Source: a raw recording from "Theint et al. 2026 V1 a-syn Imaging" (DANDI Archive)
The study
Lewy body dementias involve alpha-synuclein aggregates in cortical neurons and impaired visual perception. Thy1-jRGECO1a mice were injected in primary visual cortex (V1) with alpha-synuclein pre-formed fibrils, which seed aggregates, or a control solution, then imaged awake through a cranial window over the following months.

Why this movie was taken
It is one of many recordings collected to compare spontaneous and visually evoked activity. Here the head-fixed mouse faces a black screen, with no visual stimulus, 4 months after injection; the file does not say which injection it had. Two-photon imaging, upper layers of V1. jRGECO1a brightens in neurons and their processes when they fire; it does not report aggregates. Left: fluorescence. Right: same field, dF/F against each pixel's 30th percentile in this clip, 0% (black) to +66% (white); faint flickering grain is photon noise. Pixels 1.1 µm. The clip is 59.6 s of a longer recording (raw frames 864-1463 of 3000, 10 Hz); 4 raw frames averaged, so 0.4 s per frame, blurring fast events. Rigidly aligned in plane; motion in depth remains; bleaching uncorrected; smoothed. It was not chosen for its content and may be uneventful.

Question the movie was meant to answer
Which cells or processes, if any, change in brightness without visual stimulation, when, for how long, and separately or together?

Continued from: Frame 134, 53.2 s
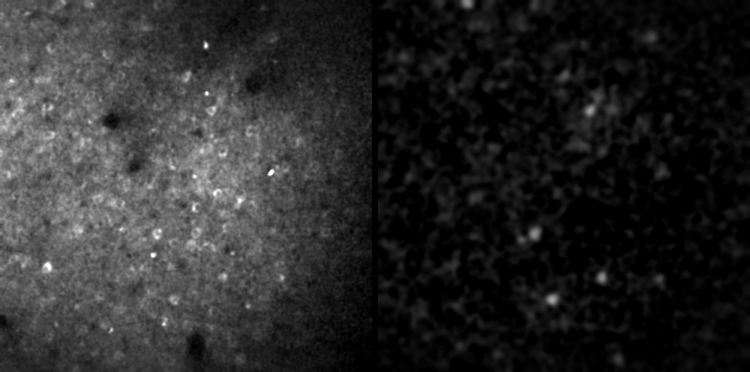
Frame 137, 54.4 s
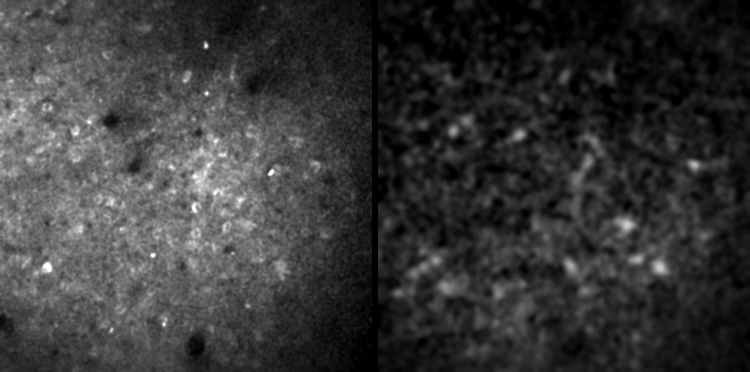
Neuronal firing passes from scattered single cells to a broad rise in the lower field. The three lower somata raised at 53.2 s fall to less than half by 53.6 s, the ordinary speed of calcium clearance, while a close neighbour of one rises. The upper soma strengthens slightly at 53.6 s and clears by 54.0 s, so it was active for about two frames.

At 54.0 s two adjacent somata near the upper of the two central vessel gaps brighten, one intensely, and both have lost a third or more of their rise by 54.4 s, a short paired burst.

Neuropil rises across the field to 6-7% above its typical level, most in the lower field while the top stays low. By 54.4 s several lower cells toward the side edge fire with it, one with an irregular outline perhaps including dendrites, and the side-edge cell rises again. The tissue does not shift or distort, so regional shared input is the better explanation. A long, thin rise about 90 µm long also crosses the central field at 54.4 s. It could be a dendrite carrying calcium, perhaps of a deeper cell, but one frame cannot establish that.

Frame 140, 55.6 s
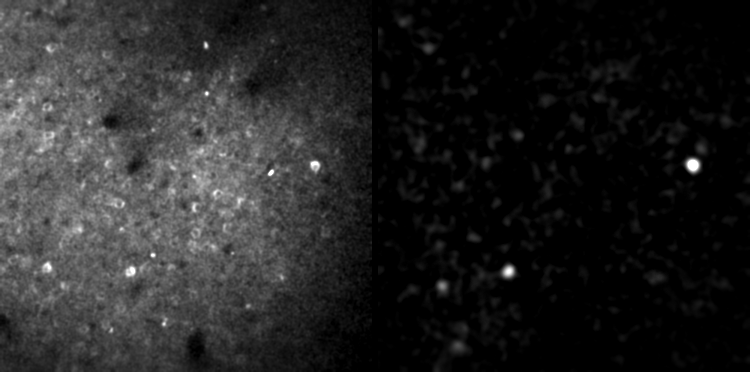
Two widely separated neurons fire together, the clearest joint burst in this stretch. The side-edge cell, already raised since 54.4 s, is moderate at 54.8 s while the lower-field cell is weaker; both are intense by 55.2 s as the neuropil drops from about 8% above its typical level back to it. Their growth against falling neuropil strongly favours bursts of spikes. By 55.6 s the lower soma is somewhat weaker, with its dark nucleus clearer, as expected when calcium clears; the side-edge cell has fallen by a smaller proportion from a higher peak. Shared input, perhaps left over from the broad rise, could align them, though one coincidence may be chance: the side-edge cell has fired many times without this partner.

The broad rise peaks at 54.8 s and ends abruptly, with neuropil about 4% below typical by 55.6 s and compact steady profiles unchanged, so shared activity probably collapsed while these two cells kept firing. The lower cells toward the side edge have weakened or cleared by 54.8 s, consistent with short bursts, and the thin central rise is no longer distinct.

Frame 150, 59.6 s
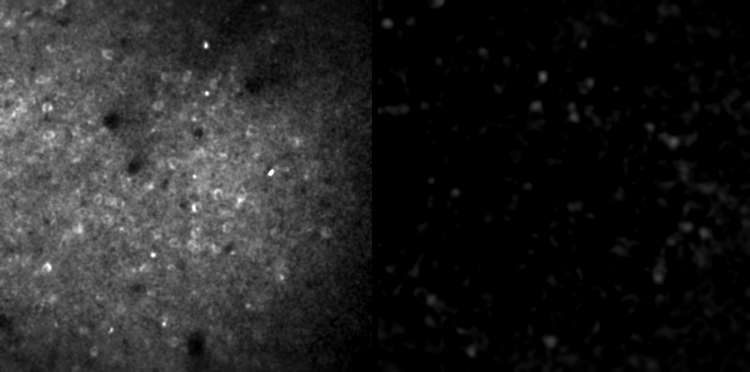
One upper-corner neuron sustains a bout while others fire briefly, before the population falls quiet at the end of the clip. Its signal climbs from faint at 55.6 s through 56.4 and 56.8 s to a peak at 57.2 s, and is weak by 57.6 s. So slow a climb needs repeated, increasing spiking. This site also fired at 14.4 and 28.8 s. The two jointly active cells fade stepwise, to about half at 56.0 s and a faint remnant at 56.4 s, which is calcium clearance after firing stopped at about 55.6 s.

A top-edge cell is raised from 56.4 to 57.2 s. A central soma is intense at 56.8 s and still moderate at 57.2 s, and another beside the steady bright profile is raised at 57.6 s. Neuropil is slightly raised at 56.4 s, dips about 6% below its typical level at 57.2 s, and by 57.6 s is brightest in the upper-central field, probably regional input.

At 58.8 s neuropil is about 10% below typical nearly everywhere while compact steady profiles stay fully bright, probably another brief lull. The scattered rises at 59.6 s are too weak to call spiking. The clip ends without sustained, field-wide firing.

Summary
Layer 2/3-depth or nearby V1 pyramidal neurons, probably driven by recurrent, thalamic and state-related input, fired in brief bouts while the mouse faced a black screen. Spikes admit calcium, which brightens jRGECO1a; in V1 of Thy1-jRGECO1a lines its half-decay is 0.1-0.2 s (PMC6181368), and here strong rises fell to about half in 0.4 s and a sixth in 0.8 s. The active set turned over within seconds, and two neighbours fired together at 10.8 s. Looser groups followed at 14.4, 24.4, 27.2, 30.8 (the largest, about ten cells) and 33.2-33.6 s, two distant cells peaked together at 55.2 s, and one upper-corner neuron climbed to a peak at 57.2 s. The neuropil also rose and fell across the field, from about 11% above its typical level (30.4-30.8 s) to 13% below (42.4 s). Compact steady profiles kept full brightness and quiet rings and vessel gaps held position through the low moments (for example 12.4, 20.8, 34.8, 41.6, 42.4-43.2 and 58.8 s). These were therefore probably brief lulls in shared activity, not depth shifts. No sustained field-wide firing was seen, and the movie cannot show whether fibrils altered any of this.

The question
Scattered somata brighten without a stimulus, about three at a time on average. Roughly seven in ten bouts last one 0.4 s frame and nine in ten at most 0.8 s; a few reach about 2 s. They act mostly separately but not independently: the number of active cells varies more than chance overlap predicts and follows the neuropil, averaging about one in the dimmest frames, three typically and five in the brightest. Clear cases are the pair at 10.8 s, the central ring at 33.2-33.6 s, the central-lower cell at 40.8-41.6 s, and the distant pair at 55.2-55.6 s, which grew while neuropil fell. Neuropil changes can be regional (upper field at 30.4 and 37.2 s, lower at 18.8 and 54.4 s). Individual processes are not convincingly resolved; a thin rise at 54.4 s may be a dendrite. In-plane movement stayed near 1 µm and did not follow the dimming; very small depth movements cannot be excluded. Averaging to 0.4 s hides firing order.

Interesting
1. A few cells recur. One side-edge soma fires in about eight bouts, mostly after 30 s, a lower-field soma in about as many, and a central-lower one at 0.0, 8.8, 41.2 s and other times. I am fairly sure each site is one cell, but not that such unequal recruitment is unusual. Tracking cells through the full recording, with shuffled controls, would test this.

2. Several compact profiles stay very bright without matching rises. They could be indicator accumulated in lysosomes (reported for these Thy1 lines, PMC6181368, and for viral jRGECO1a, PMC4846379), autofluorescent deposits or unhealthy cells with high calcium. I am sure of the steadiness, not the cause. Spectral or lifetime imaging, then histology with lysosomal and alpha-synuclein markers, would separate these.

3. The neuropil drops by up to 16% of its mean within 0.4 s, and usually recovers in under a second. In V1, neuropil signals vary coherently over at least 200 µm (PMC5519560), so fast swings in shared input are plausible; arousal is a possible driver. I am fairly sure the lulls are not gross movement or lost light, less sure of their origin. Simultaneous running and pupil recording, field potentials and a calcium-insensitive marker would test it.

